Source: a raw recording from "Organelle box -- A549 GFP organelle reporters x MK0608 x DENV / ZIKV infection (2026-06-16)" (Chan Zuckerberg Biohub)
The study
Live A549 human lung adenocarcinoma cells carrying one GFP organelle marker and one mCherry virus reporter are imaged with or without dengue or Zika virus, in DMSO (vehicle) or MK-0608, an inhibitor of viral genome replication.

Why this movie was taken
It is one of 9 fields of the uninfected, DMSO control for this marker; companion wells are uninfected with 30 µM MK-0608, or Zika-infected with DMSO or MK-0608. It was not chosen for what it shows. Top left: GFP-tagged G3BP1, a stress granule marker (maximum projection, which may miss part of the cells' depth). Top right: label-free phase, one plane. Bottom left: mCherry pAL17, a Zika translocation sensor; from general knowledge, such sensors are anchored in the endoplasmic reticulum and move to the nucleus when cut by viral protease. Bottom right: merge, GFP green, mCherry magenta. Spinning-disk confocal, 0.353 µm per pixel. Only 4 frames, at 0, 6, 12 and 18 h after the first, so cells can move, divide or detach unseen between frames. Contrast is fixed, gamma 0.7; bright parts can saturate. No bleaching, drift or focus correction. Fields of one well may overlap.

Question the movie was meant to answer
Without virus or drug, how are G3BP1 and the sensor distributed in the cells, and do they, or the cells' shape and number, change over 18 h?

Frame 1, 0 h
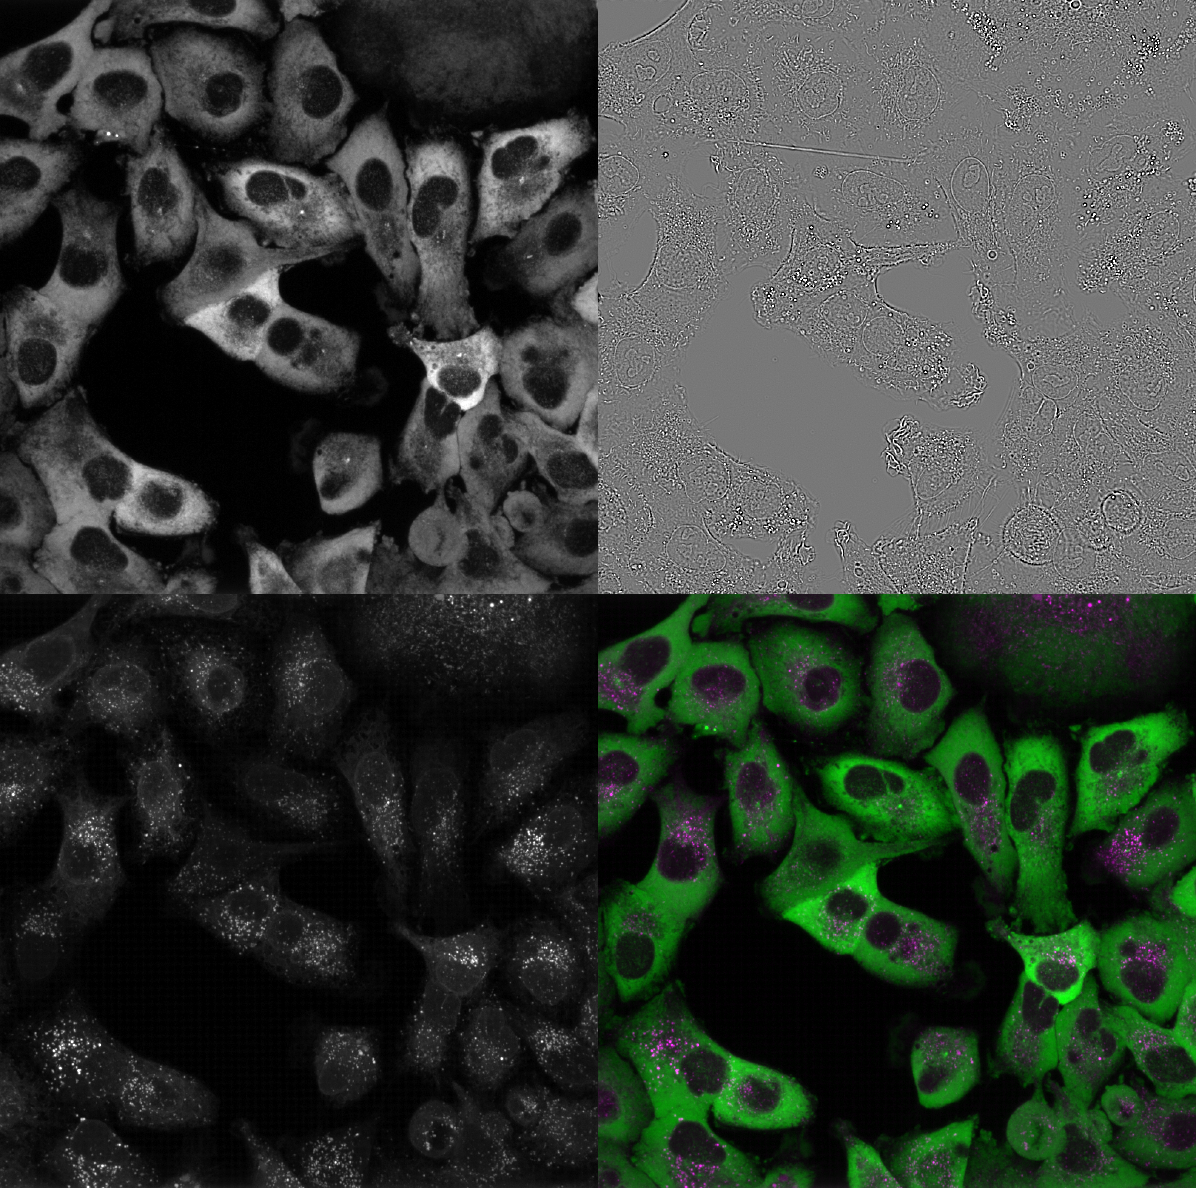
These A549 cells, a lung adenocarcinoma line with epithelial origins, are unstressed by virus or drug, and G3BP1 sits where it is expected at rest: spread through the cytoplasm and excluded from nuclei. G3BP1 is an RNA-binding protein that condenses untranslated mRNA into stress granules when translation initiation stalls (PMC10830107). Here roughly a third of the cells hold a clear bright G3BP1 spot, usually one or a tight cluster beside the nucleus, too few per cell to suggest a stress response; brightness differs between neighbours, probably because they express different amounts of the fusion.

The sensor should stay tethered to the ER until viral protease frees it to enter nuclei. A faint signal spreads through the cytoplasm and rims many nuclei, consistent with ER and nuclear envelope, while the brightest signal is in puncta clustered beside nuclei, perhaps lysosomes, where mCherry keeps its fluorescence (PMC3931630), though no lysosomal marker tests this. Nuclei are dim beside the puncta but about as bright as the diffuse cytoplasm, perhaps from ER above and below them.

The cells form an incomplete sheet around an open gap that leaves room to migrate. Several nuclei are lobed or divided, common in this aneuploid line. One large rounded cell in a crowded area is in mitosis: its nuclear outline is gone, a narrow G3BP1-free bar marks the metaphase plate, and sensor is cleared from the cell's centre, as ER is kept out of the spindle (PMC9066052). A smaller rounded cell nearby may be dividing or detaching.

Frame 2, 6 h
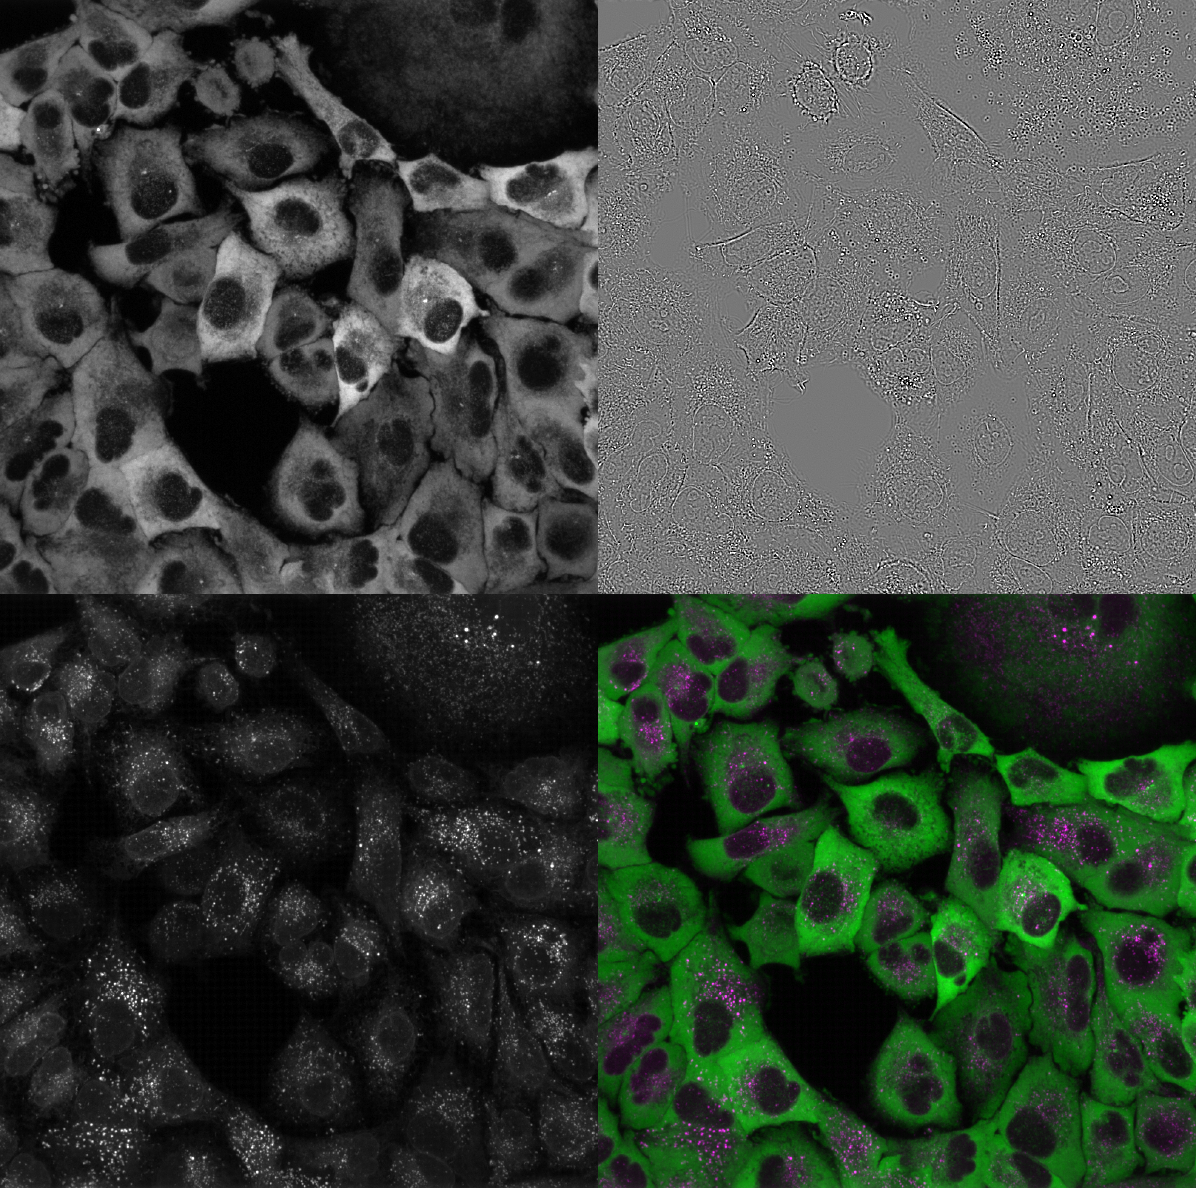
The cells are closing the gap: over 6 h they have spread and moved into it, shrinking it from roughly 7,000–8,000 to about 2,000 µm², bordered by tapered or broad cell edges. In other epithelial-type cultures this is driven by actin-based protrusion into free space. More cells now occupy the field, with visible nuclei up from about 33 to 49, through division, arrival from outside, or both.

Division is visible near the upper edge. Two matching rounded cells lie side by side, each with a narrow G3BP1-free bar of chromatin, the two bars roughly parallel and facing each other, and with blebs around the cortex. They are very probably sisters just after chromosome separation, in telophase or leaving it, before spreading again. A closely paired set of small cells near the opening could be slightly older daughters.

The metaphase cell seen earlier is no longer rounded; spread cells occupy its place, including an adjoining small pair that could be its daughters, though the lineage was not followed.

A very large, dim cell in the upper corner now shows two nuclei, so it is probably a thinly spread, multinucleate giant.

Despite this remodelling, G3BP1 stays diffuse and cytoplasmic with isolated bright spots, so crowding has not triggered widespread stress granules. The sensor remains perinuclear and punctate, with nuclei no brighter than the diffuse cytoplasm, giving no sign of cleavage.

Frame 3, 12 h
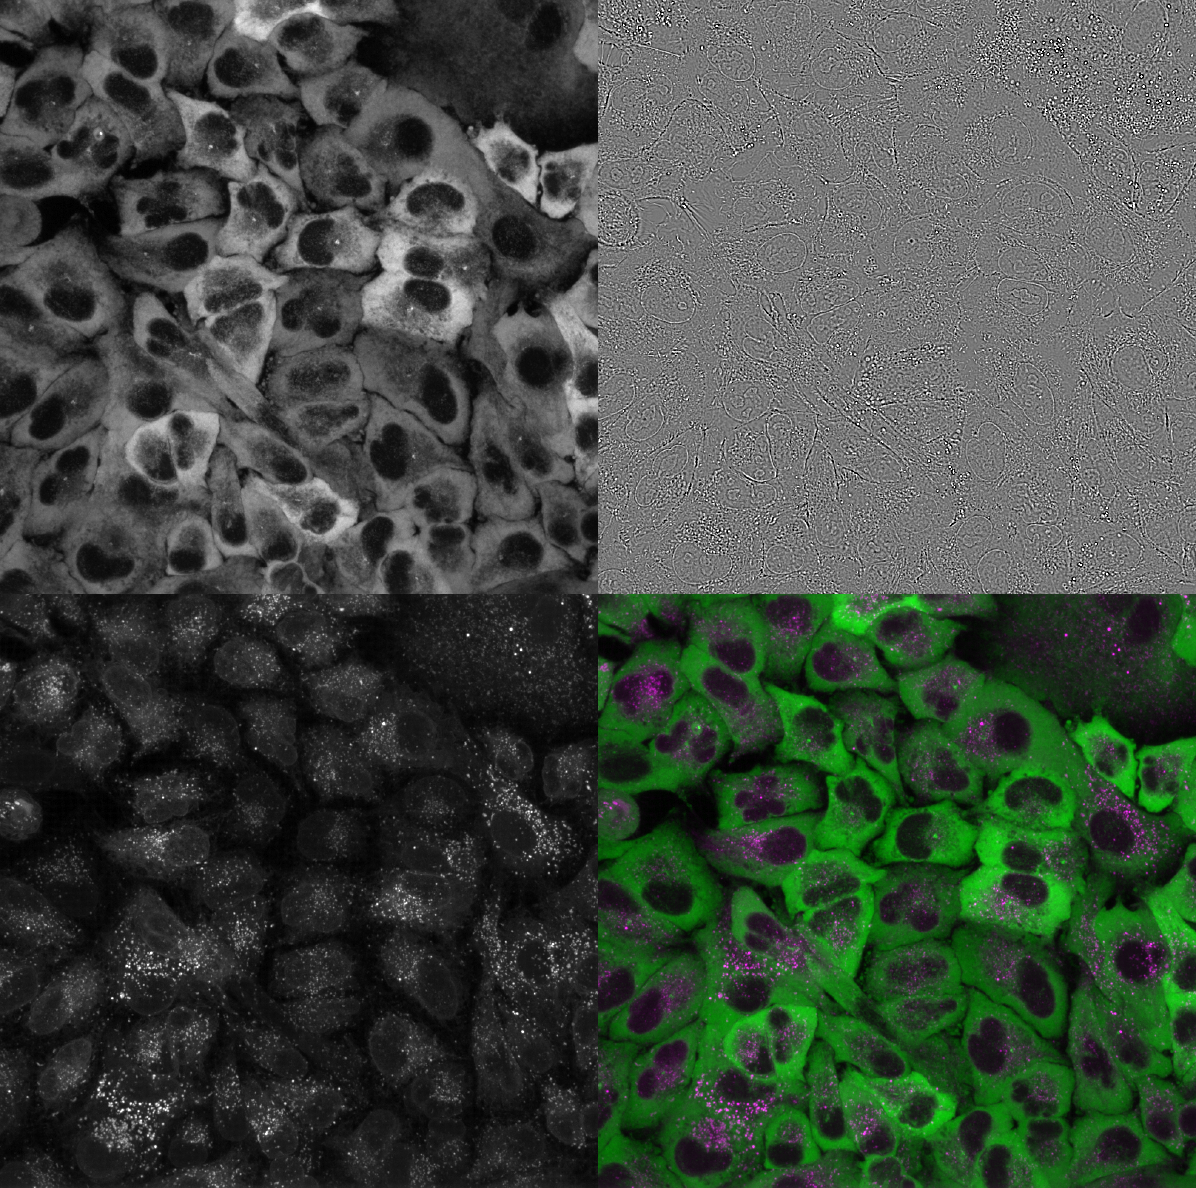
The sheet has closed: cells have filled the central opening and most of the space beside the giant cell, leaving only slivers between neighbours. Visible nuclei have risen further, to about 67, twice the starting number in 12 h. A549 cells divide about every 21 h (PMC4964947), which would add only about half as many, so cells have probably also crawled in from outside. Division contributes, because several adjacent pairs share a straight interface and similar G3BP1 brightness, as expected of daughters inheriting one parent's fusion level. One bright pair sits where a single bright cell lay at 6 h; the split itself fell between frames, and some other paired nuclei may belong to one binucleate cell. Many cells now look smaller and more tightly packed.

The blebbing sister pair is gone and spread cells lie in its place, as expected if the daughters reattached and flattened. Another smooth, rounded cell without clear nuclear exclusion of G3BP1 is at the left edge, probably in mitosis, though no chromosome plate is visible.

The giant cell persists, with neighbours now lining its border.

Near confluence still elicits no stress response: G3BP1 remains diffuse, with one or a few small spots in many cells, too few for widespread stress granule assembly. Sensor puncta stay perinuclear, and nuclei are no brighter than the diffuse cytoplasm, so there is still no sign of cleavage.

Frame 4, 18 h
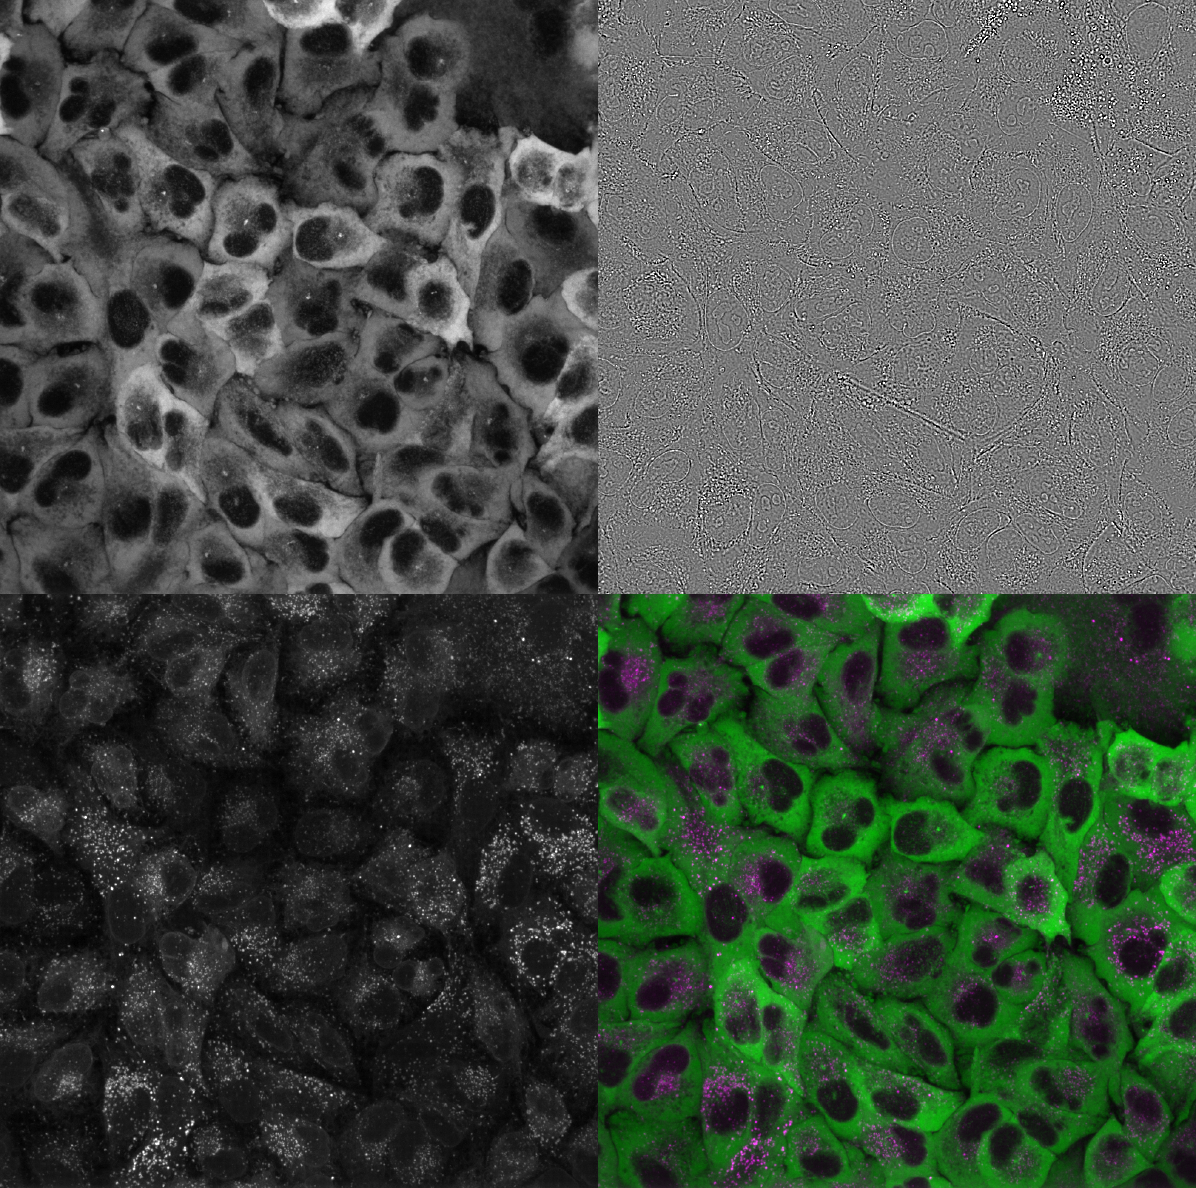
The sheet has shifted from filling space to rearranging within it. Nearly confluent cells keep sliding past one another and changing shape, leaving only narrow gaps. The bright central pair remains adjacent, now with a clearer notch between two cell bodies; this favors two sister cells over one binucleate cell, though their division was not seen. The bright pair on the right no longer sits together. Cell number rises little, from about 67 to 72 visible nuclei, and no clear mitotic figure is visible in this frame.

Smaller cells now occupy much of the giant cell's former area, so it has retracted, moved partly out of view, or been overlapped. Beside it, two bright cells have become compact and abutting, with G3BP1 signal over their nuclei. They are probably thicker, so projection adds cytoplasm above the nucleus.

G3BP1 otherwise stays diffuse. Two neighbouring central cells each appear to keep a single compact spot beside or in the cleft of the nucleus from the previous frame, and many other cells carry a similar one. One spot in this position, rather than many scattered through the cytoplasm, looks more like a lasting body, perhaps near the centrosome, than a stress response. Sensor puncta still surround nuclei that are no brighter than the diffuse cytoplasm, so 18 h of growth and crowding produced neither widespread stress granules nor evident sensor translocation.

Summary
These A549 cells are dividing and growing into a sheet while showing no general stress response. G3BP1 stays diffuse in the cytoplasm while translation is normal and condenses untranslated mRNA into granules when initiation stalls (PMC10830107). The sensor should remain ER-tethered unless viral protease cuts it.

At 0 h, spread cells surround a wide gap. By 6 h they have moved into most of it, and by 12 h the sheet is nearly continuous. Visible nuclei rise from about 33 to 49 to 67, then to 72 at 18 h. Division is caught twice: a metaphase cell at 0 h, its chromosome plate a bar without G3BP1, and a blebbing sister pair, probably in telophase, at 6 h. Because A549 cells divide about every 21 h (PMC4964947), doubling in 12 h probably also needed cells migrating in. As cells pack, many become smaller, and from 12 to 18 h they mainly rearrange. A giant cell's visible area shrinks as neighbours occupy its edge. G3BP1 and the sensor keep the same basic distributions throughout.

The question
G3BP1 is diffuse in the cytoplasm and largely excluded from nuclei, with one or a few isolated spots in roughly a quarter to half of the cells. The sensor forms puncta, often beside nuclei, over a faint cytoplasmic and nuclear-rim signal; nuclei are dim beside the puncta but about level with the diffuse cytoplasm. All four frames show this, so neither marker visibly redistributes. The number of bright G3BP1 spots stays level while cell number doubles. Cell density rises and shapes become more compact, most clearly from 0 to 12 h.

The movie answers the question clearly for these overall patterns, but only partly for change over time. Stress granules can form and dissolve within 6 h, losses and arrivals are unseen, and bleaching or focus could alter intensity. Both reporters can respond: in two companion Zika-infected fields, many cells hold numerous G3BP1 granules and nuclei fill with sensor by 12 to 18 h, which never happens here.

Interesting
1. Many cells hold one compact G3BP1 spot near the nucleus, sometimes in its cleft; two neighbouring central cells seem to keep theirs from 12 to 18 h. It could be a fusion-protein aggregate or a body near the centrosome rather than a stress granule. I am sure the spots exist, unsure of identity. Staining for TIA1, eIF3 and pericentrin, plus cycloheximide, which dissolves stress granules, would help.

2. The sensor is more punctate than an ER-wide protein should be, and puncta load varies greatly between cells. mCherry keeps its fluorescence in lysosomes (PMC3931630), so it may survive there after sensor turnover. In the metaphase cell the sensor is cleared from the centre, as ER is from the spindle (PMC9066052), which supports an ER pool. The pattern is clear, the cause of the puncta a guess. LAMP1 and ER co-labelling, with bafilomycin, would test it.

3. The giant cell carries two nuclei (6 h), dim G3BP1 and scattered sensor puncta. It may be polyploid after failed cytokinesis or fusion, or senescent, with thin spreading lowering its signal; flattened, multinucleate giants are known in drug-treated A549 cultures (PMC6199859). Size is certain, origin unknown. DNA content, β-galactosidase staining and frequent lineage imaging would separate these.

